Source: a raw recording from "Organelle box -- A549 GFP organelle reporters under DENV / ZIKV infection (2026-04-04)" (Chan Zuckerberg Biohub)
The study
Live human lung adenocarcinoma cells (A549), each well carrying one GFP-tagged organelle marker, were filmed uninfected or with Dengue or Zika virus. The collection allows organelles to be compared across these conditions over time. The GOLGA2 line has two wells per condition, with 18 fields per condition.

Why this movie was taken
It is one uninfected control field, from well B1; no virus was added. Left panel: GFP-tagged GOLGA2, a Golgi apparatus marker, as a maximum projection that may not span the full cell depth. Right panel: label-free phase of the same field, one plane, reconstructed from brightfield. Spinning-disk confocal, 0.352 µm per pixel. There are only 5 frames, at 0, 6, 12, 18 and 24 h after the first frame; filming began a few hours after virus was added to the infected wells. Cells can move, divide or detach unseen between frames. Fluorescence is shown with gamma 0.7 and fixed contrast, and the brightest parts can saturate. Bleaching, drift and focus were not corrected. Fields of one well may overlap and are not independent replicates. The field was not chosen for what it shows.

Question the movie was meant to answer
Without virus, what do the Golgi marker's shape, position and brightness, and the cells' number and shape, do over 24 h, if anything changes?

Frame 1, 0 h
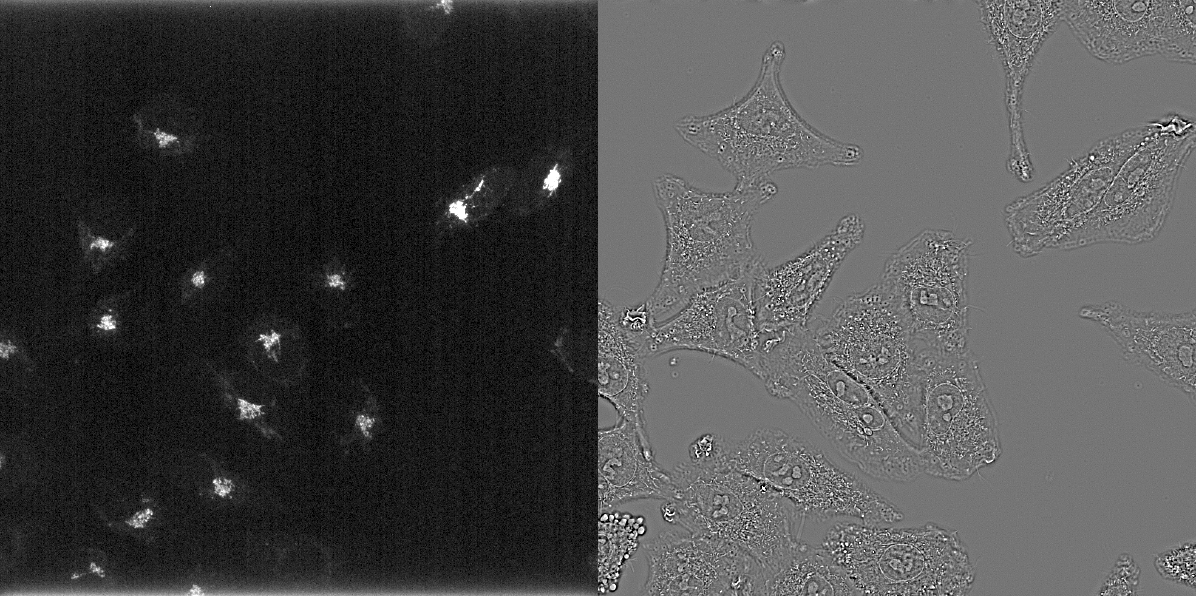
These A549 cells each keep a single Golgi ribbon, stacks of cisternae linked side by side and gathered near the centrosome by dynein moving along microtubules. GOLGA2 (GM130) is a matrix protein on the cis face, where other work shows that it helps tether vesicles arriving from the ER and link stacks into the ribbon. The tag therefore reports where the cis-Golgi is and how it is organised, not how much cargo it moves. In other cells the ribbon breaks up at mitosis and re-forms afterwards, and stress or apoptosis can also scatter it. This uninfected well shows how much the organelle and cell population vary without virus.

At the start the cells are in interphase-like condition: most are flat, with visible nuclei and nucleoli, in loose islands with open substrate around them, and several extend long tapered processes typical of crawling cells. Nearly every marked cell holds one compact, lacy cluster, as expected of an intact ribbon. Two neighbours are far brighter, partly saturated, and one sends a strand of Golgi away from its main mass; they probably express more tagged protein, and may be sisters. A coarsely beaded cell at the lower left edge may be dying. I see no clear mitotic cell.

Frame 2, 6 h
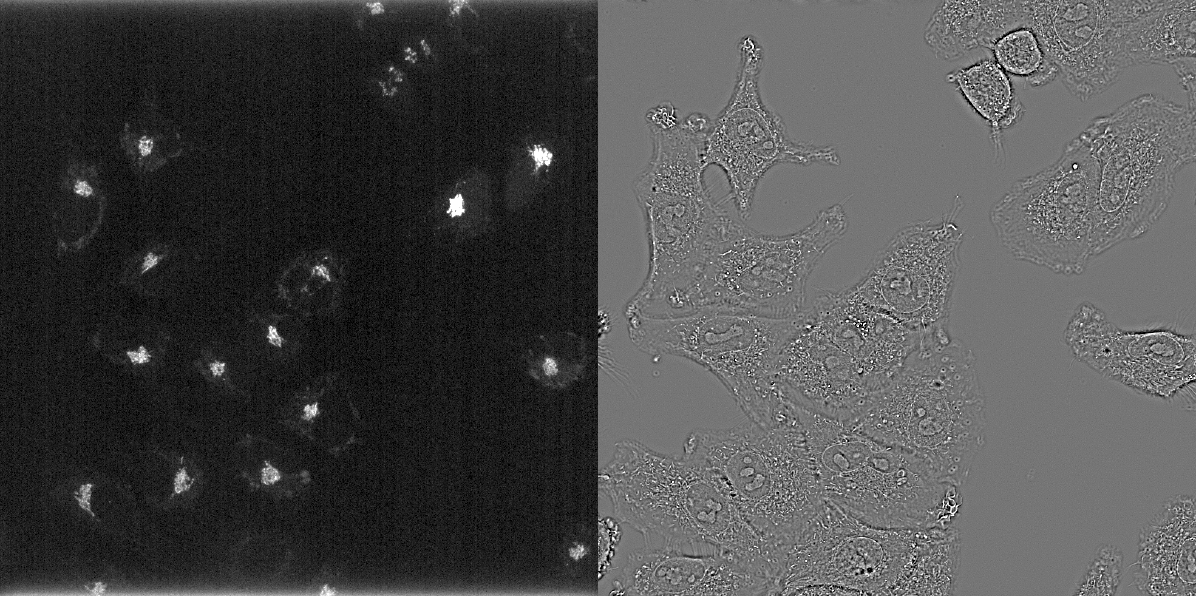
A cell has very probably just divided: two small, rounded, dense cells now sit side by side at the edge of the upper island, the lower one trailing fine fibres like those left when a cell rounds up. Each holds several separate GOLGA2 clusters instead of one ribbon, as expected in telophase or early G1, before inherited Golgi fragments rejoin. In other cells, mitotic CDK1 phosphorylates GM130 and blocks its binding to the tether p115; its reversal at mitotic exit helps cisternae rebuild. The tapered cell seen nearby at 0 h may be the mother, but division itself fell between frames. Stress rounding is less likely, given the matched pair.

Elsewhere the ribbons stay compact while cells crawl and reshape, so motility has not scattered the organelle. The bright neighbours have spread broad, thin margins, and the strand in one is no longer visible, suggesting it was a transient ribbon extension. The central islands have drawn closer together.

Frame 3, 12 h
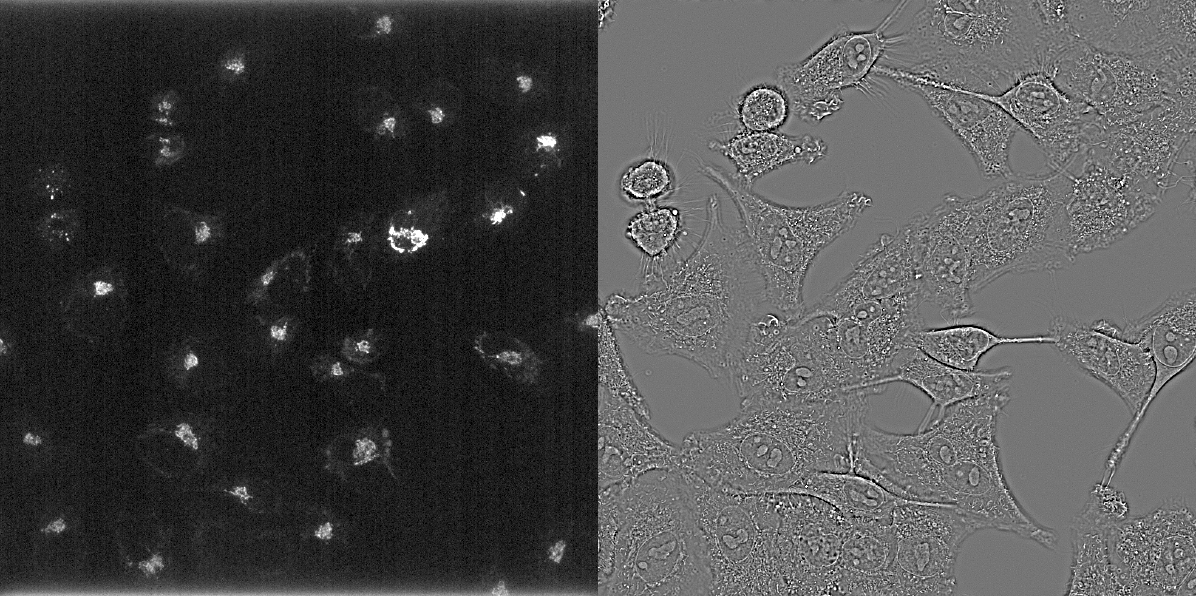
The population is dividing. Two rounded cells at the left edge, ringed by retraction fibres, hold GOLGA2 as fine scattered puncta, as expected in late mitosis or just after. Above them, a round cell touches a spreading partner, each with a few clumps, probably a slightly later sister pair. The daughters proposed at 6 h appear to have spread into tapered cells, each with one compact ribbon, which supports Golgi reassembly rather than stress. Marked Golgi have risen from about 20 to just over 30; division contributes, but cells moving into view probably do too. A typical ribbon now carries about a quarter less marker, as expected if many belong to new daughters or to dimmer arrivals, though bleaching and focus could contribute.

Three very bright cells now replace two. Two have fragments strung between them and each carries less marker than either bright cell did at 6 h, so they are probably sisters that shared their mother's tagged protein. The third carries more signal than before and has opened its ribbon into a broken ring beside the nucleus. It may be preparing to divide: in RPE1 cells the ribbon leaves the centrosome in S phase and spreads around the nucleus by G2 (PMC7290758). High tag expression could also contribute; the cell is still flat, with no sign of death.

Most other ribbons stay compact as cells fill open substrate, and some thin cells extend long processes. Golgi scattering therefore occurs without virus, mainly in round, paired cells.

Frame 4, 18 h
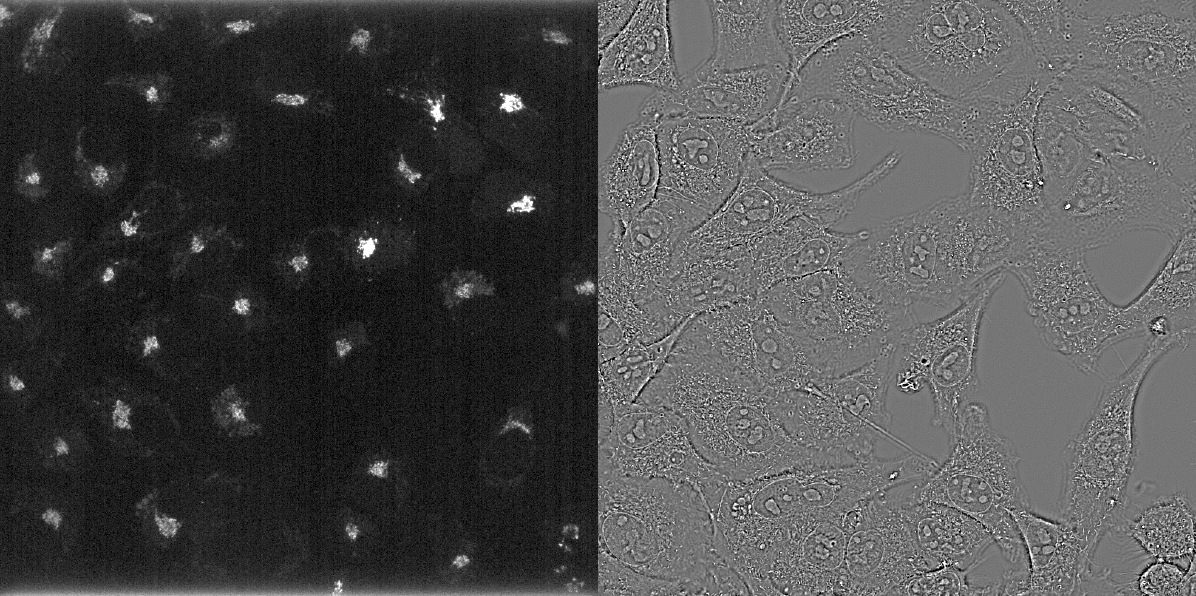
The dividing cells have gone back to interphase and rebuilt their Golgi. No round cells remain where the left-edge pair and the pair above it stood; flat cells fill that area, most with a compact GOLGA2 cluster. That fits mitotic scattering followed by reassembly, and argues against death, though individual daughters cannot be tracked across 6 h.

The cell with the broken ring has probably divided too. The ring is gone, four very bright cells now replace three, and the two likeliest daughters each hold a dense cluster with little more than half the ring's signal. The ring would then have been ribbon opening before mitosis, as in G2 cells elsewhere, where unlinking the ribbon is needed for mitotic entry (PMC10941482). A single cell closing its ring while another bright cell moved in is less likely but not excluded, since saturation limits the comparison. Another of the four trails strands and puncta.

At the lower right, two adjoining rounded cells hold separate GOLGA2 clumps, probably new sisters, one perhaps already spreading. Marked Golgi now number nearly 40, through division and probably some immigration. The islands have merged into a near-continuous sheet at the left. Ribbons elsewhere mostly stay compact, some stretched along the nucleus; a cell of ordinary brightness at the upper left has its ribbon drawn out into loose patches, so opening is not confined to the bright cells.

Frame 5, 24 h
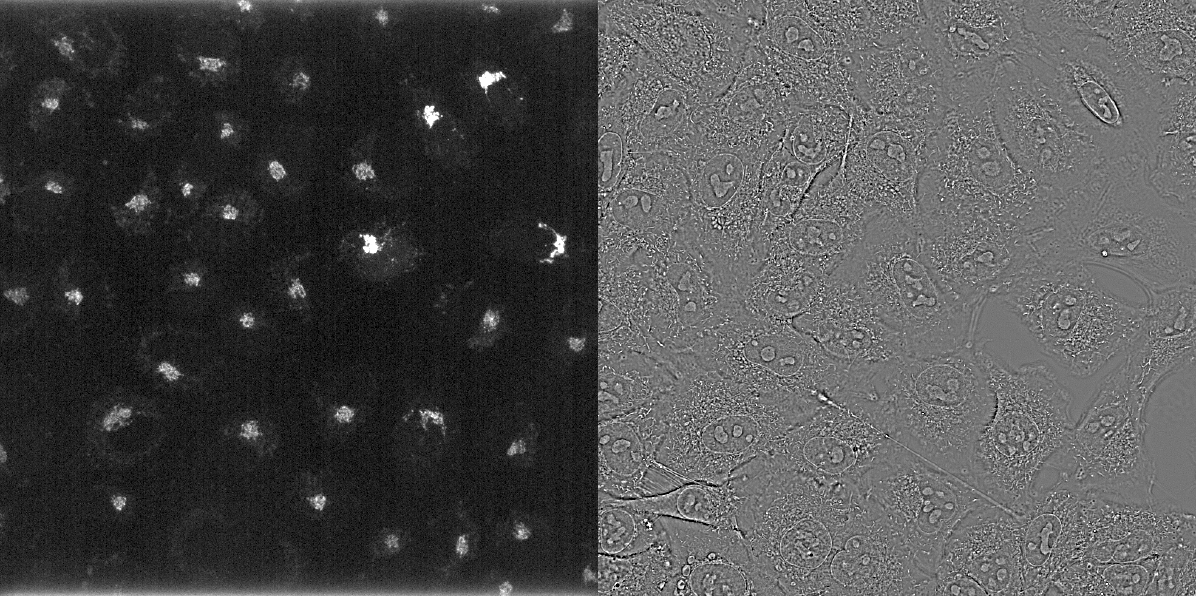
The A549 cells have spread into a nearly continuous sheet with only small gaps at the right, and almost all keep a compact GOLGA2 ribbon beside the nucleus. Crowding has therefore not scattered the Golgi. Where the rounded pair sat at the lower right, flat cells now carry compact clusters, which again fits reassembly after division, though their identity was not followed. I see no clear mitotic cell, and marked Golgi rise only slightly, to just over 40. Density may be slowing division, but one snapshot cannot show that.

Four very bright cells remain close to where four stood at 18 h, yet their ribbons have changed differently. The one trailing strands is now more compact, while one compact at 18 h has opened into a branched arc in a flat cell. A cell of ordinary brightness also has an arc along its nucleus, so high tag expression is not needed. Interphase ribbons evidently change shape without the cell rounding; progress through S phase and G2, when ribbons spread in RPE1 cells (PMC7290758), is one possible cause. One bright cell has a narrow, sharply outlined nucleus; squeezing or early stress could explain it, and a narrow ridge beside that Golgi at 18 h suggests that it was already compressed. Ordinary ribbons carry about as much marker as at 18 h, so Golgi opening without virus remains local and occasional.

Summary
A549 cells gather cis-Golgi stacks beside the nucleus through dynein-driven transport along microtubules. GOLGA2 reports that arrangement, not secretory activity. At 0 h, loose islands of flat, crawling cells mostly hold compact ribbons. At 6 h, a small rounded pair carries separate clusters, and at 12 h a left-edge pair has fine puncta, as expected around division. At 18 h, flat cells, mostly with compact ribbons, occupy the left edge, while another rounded pair at the lower right has separate clumps. By 24 h flat cells stand there too. In other cells, mitotic CDK1 phosphorylates GM130 and blocks p115 binding (PMC6754406), and reversal lets the ribbon rebuild; these snapshots fit that cycle, but no division or daughter was followed continuously. Marked Golgi rose from under 20 to just over 40, about doubling between 6 and 18 h. Division alone would need nearly every cell to divide in those 12 h, so cells probably also moved in as islands became a nearly continuous sheet. A few flat cells, mostly very bright but some ordinary, also opened their ribbons.

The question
Partly answered. Without virus, most flat cells keep a compact ribbon beside the nucleus in all five frames, despite crawling and crowding; the typical cluster's spread (radius of gyration) stays at 2.1 to 2.4 µm. Scattering is mainly in rounded pairs (6, 12 and 18 h), with occasional opening in very bright cells (0, 12, 18 and 24 h) and in a few ordinary ones (18 and 24 h). The median marker signal of an ordinary Golgi falls by about a quarter between 0 and 12 h, then holds steady. Two other uninfected fields show no clear fall over 0 to 12 h, so general bleaching is an unlikely full explanation; division into smaller shares and dimmer arrivals are better candidates. Saturation and uncorrected focus keep this approximate. Marked Golgi more than double, and cells change from tapered crawlers in islands to a packed sheet (0 versus 24 h); the two other fields gained less (about 19 to 23 and 26 to 39). Six-hour gaps hide transitions, and so few fields cannot give the control's normal range or any viral effect.

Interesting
1. Very bright cells went from two (0 and 6 h) to three (12 h) and four (18 and 24 h), as if each of the first two divided once. The 12 h pair and the likely daughters of the ring cell each carry less marker than their presumed mothers. The ring may therefore be ribbon opening before mitosis, as in G2 (PMC7290758), rather than an effect of high expression. Moderate confidence for lineage, low to moderate for cause. Test: image every 10 minutes with a cell-cycle reporter, titrate the tag and compare another Golgi marker.

2. Some flat cells show only faint GOLGA2 haze without a clear cluster. Haze persists near the lower edge in all five frames, around one nucleus at 0 and 6 h and two adjacent nuclei from 12 h; similar cells occur in other uninfected fields. Such persistence favours low tag expression, perhaps inherited, over a passing Golgi dispersal, but a cluster outside the projected depth remains possible. Low to moderate confidence. Test: full-depth stacks with antibodies to GM130 and a trans-Golgi protein.

3. At 12 h several slender cells reach neighbours through long processes; by 24 h such cells are scarce. Sisters separating after division, or crawling cells caught before crowding, could explain this. Low to moderate confidence. Test: frequent imaging with nuclear and midbody markers at several plating densities.

